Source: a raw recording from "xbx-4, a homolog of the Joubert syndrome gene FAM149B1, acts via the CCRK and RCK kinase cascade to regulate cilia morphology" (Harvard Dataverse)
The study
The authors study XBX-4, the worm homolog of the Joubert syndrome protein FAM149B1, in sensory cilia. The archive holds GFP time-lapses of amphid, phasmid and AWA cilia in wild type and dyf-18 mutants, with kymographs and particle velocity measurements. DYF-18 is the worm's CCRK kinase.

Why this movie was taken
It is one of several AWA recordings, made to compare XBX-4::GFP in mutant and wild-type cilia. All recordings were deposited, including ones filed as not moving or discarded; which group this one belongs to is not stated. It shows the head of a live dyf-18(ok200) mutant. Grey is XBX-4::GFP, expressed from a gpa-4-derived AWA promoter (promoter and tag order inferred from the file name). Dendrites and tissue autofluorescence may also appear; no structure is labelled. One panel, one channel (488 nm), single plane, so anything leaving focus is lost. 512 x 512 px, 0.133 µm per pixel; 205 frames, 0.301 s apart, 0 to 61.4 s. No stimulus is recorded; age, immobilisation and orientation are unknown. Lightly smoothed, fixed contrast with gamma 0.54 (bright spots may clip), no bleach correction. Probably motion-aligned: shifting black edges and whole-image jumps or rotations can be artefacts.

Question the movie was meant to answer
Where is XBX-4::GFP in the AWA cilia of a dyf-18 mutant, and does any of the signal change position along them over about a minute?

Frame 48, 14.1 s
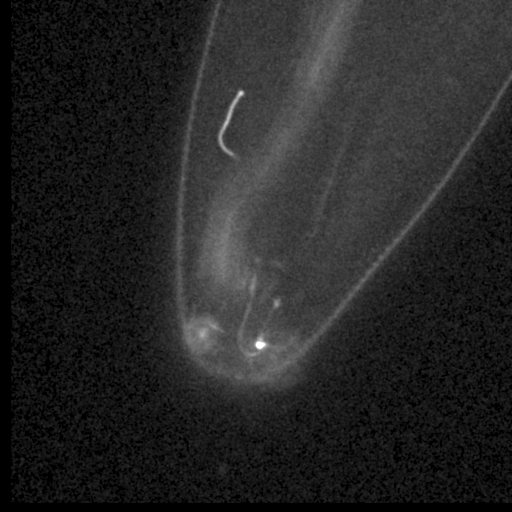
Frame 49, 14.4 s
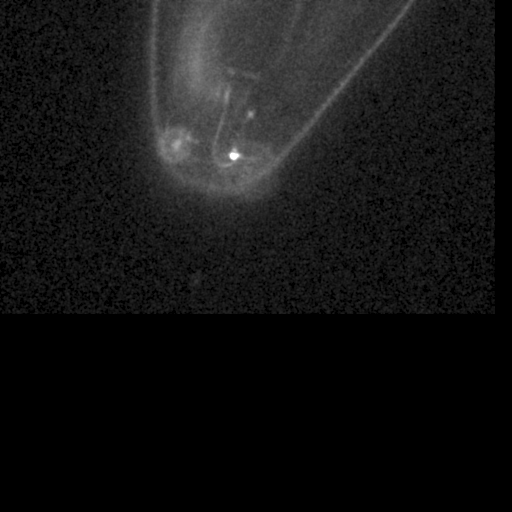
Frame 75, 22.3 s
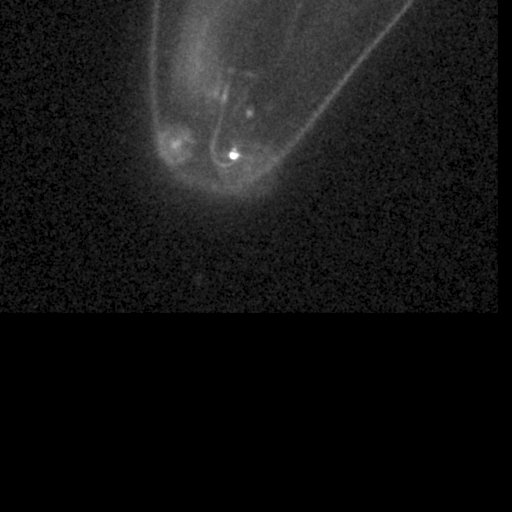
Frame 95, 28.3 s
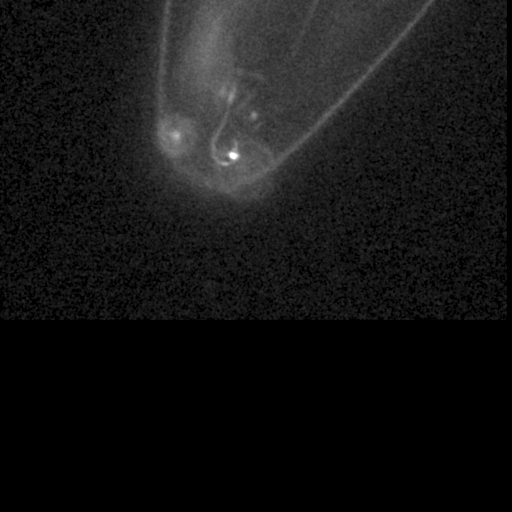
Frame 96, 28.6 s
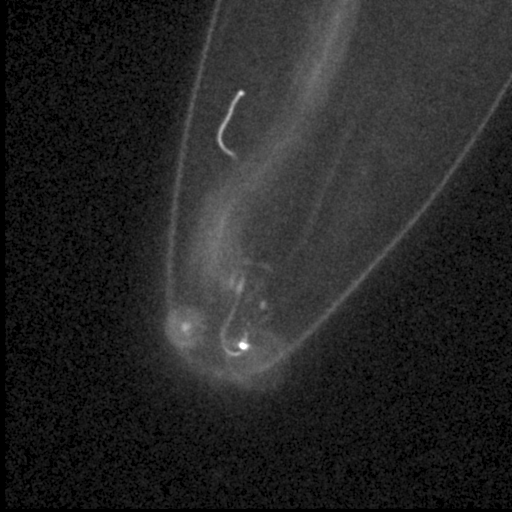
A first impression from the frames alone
Slow one-way XBX-4 peaks run along the hook in a worm without normal DYF-18. The notes follow one faint XBX-4 peak about 8 µm from the upper shaft toward the intense spot at roughly 0.5 µm/s (13-29.5 s), and a second, less certain one crossing the bend at 36-41 s. Both go the same way and none was seen returning. The contact sheets agree that the bend gains label during these periods but are too sparse to show the runs independently. If this is motor transport, part of the XBX-4 is still carried without DYF-18, more slowly than typical wild-type anterograde transport, and either return traffic is rare or too faint, or the protein is retained at the spot. Two runs in one worm cannot show that the mutation causes the slow speed.

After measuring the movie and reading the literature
One slow XBX-4 run in a dyf-18 cilium
In a worm carrying a dyf-18 mutation, one faint clump of the ciliary protein XBX-4 moved about 4 micrometres along a hooked process at about half a micrometre per second; similar runs appear in a second dyf-18 worm, and the authors made these movies to measure such movement.

Tests that are missing come first. No marker shows which end of the hook is the cilium's base, no IFT protein or motor mutant was imaged, wild type could not be measured here, and I did not test how faint or fast a returning run could be and still be found. So direction in the cell, mechanism and any effect of the dyf-18 mutation are untested.

What is seen is narrower than the first reader's claim: one of two runs, over about half its stated length. The worm has a thin hooked process running from a pair of rods, forward round the nose, and back to a very bright spot. Between about 13.5 and 23 s a peak 1 µm wide moves about 4 µm toward the spot. A free search picks 0.5 µm/s; none of 60 shuffled controls matches it, and lines just off the hook are empty. It starts slowly and speeds up, from 0.30 to 0.55 µm/s. The next stretch round the bend coincides with a posture change, and the second run coincides with brightening of the static rods, so neither is secure. Slow drift in the rods, the side blob and hook angle during the first run keeps a focus explanation at about 12%.

Processing could have contributed. This is a single plane, smoothed and aligned before deposit, and I averaged neighbouring frames to find the path. The intensities in the kymograph were read from individual frames. The secure run crosses one alignment jump (frame 49) near its slow start; nearly all its travel lies after it and before the next posture change.

Movies 009 and 010, apparently one other dyf-18 worm, show slow runs of 0.3-0.55 µm/s: in the near parts four lines each and none opposite, but one opposite line in the far part of 010. These runs leave the bright spot, the reverse of the main movie. Either the two spots are different structures or the main run is inbound. Speed and position favour outbound only slightly, 55%: kinesin-II alone moves at about 0.55 µm/s and retrograde traffic at 1.1-1.35 in other cilia. Movie 034 was unusable. Wild-type 084 gave three scattered lines over threshold, two of them opposite, and no track clear by eye.

The source paper could not be opened, but its archive record lists kymographs and velocities of XBX-4::GFP in AWA of wild type and dyf-18 mutants. Movement like this is what the authors set out to measure. It is a real but ordinary event; rare return and retention at the spot are not shown.

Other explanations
1. Inbound run, spot at or near the base (about 45% of the directed-transport case). For: the 009/010 hook leaves a similar spot on the dendrite side; a second branch appears to leave the spot at frames 183-205; a faint link with a small blob leads toward a possible dendrite. Against: half the published retrograde speed, measured in other cells. Test needed: a base or transition-zone marker; cannot be run.
2. Focus or tilt sweeping along a still filament: about 12% for run 1 on the shaft, since rods, blob and hook angle all drifted slowly then; against, the peak is 1 µm wide, the shaft mean is flat and common brightness was removed. Favoured, about 60%, for run 2 and about even for the 23-30 s bend part. Test needed: a second focal plane; cannot be run.
3. Tracing, alignment or a still crossing fibre: <5% for run 1; two tracings agree and off-hook lines are empty. Both tracings share the spot registration.
4. Membrane bulge or slow drift of label: about 5%; the uneven speed (0.30 to 0.55) does not exclude it, and there is no membrane marker.

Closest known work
Nearest opened: PMC3112216 (passages). Same: slow cilium transport in worms; kinesin-II alone 0.5-0.55 µm/s, wild-type middle segment 0.75-0.79, retrograde 1.1-1.35. Differs: IFT-dynein proteins, other cilia, no dyf-18. Nearest overall, not readable: PMC8692433, same protein, cell and mutant with velocities per its record. PMC9391949 (opened): dyf-18(ok200) and AWA cilia shape, no XBX-4 motion. PMC11593760 (passages): IFT and AWA function, no XBX-4 in the passages read. PMC3555793 (opened): related MAP kinases and IFT speed in kidney cells. PMC13126320 (passages): xbx-4 behaviour. PMC8500422 (abstract only): CCRK and retrograde ciliary trafficking. Left as new: nothing established; at most the speed and one-sidedness in individual movies, which the authors' own tables may already give.

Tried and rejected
Run 2 as an independent particle: brightness shared with the rods. One unbroken 8 µm run: posture jump. Wild-type speed comparison: 6 pieces traced, 2 of them scanned, not usable. Spot growth as retention: clips at 255. 034: frame jumps. Steady speed as proof of a motor: dropped, since speed rises from 0.30 to 0.55. Script in a check failed and was rewritten in a check.

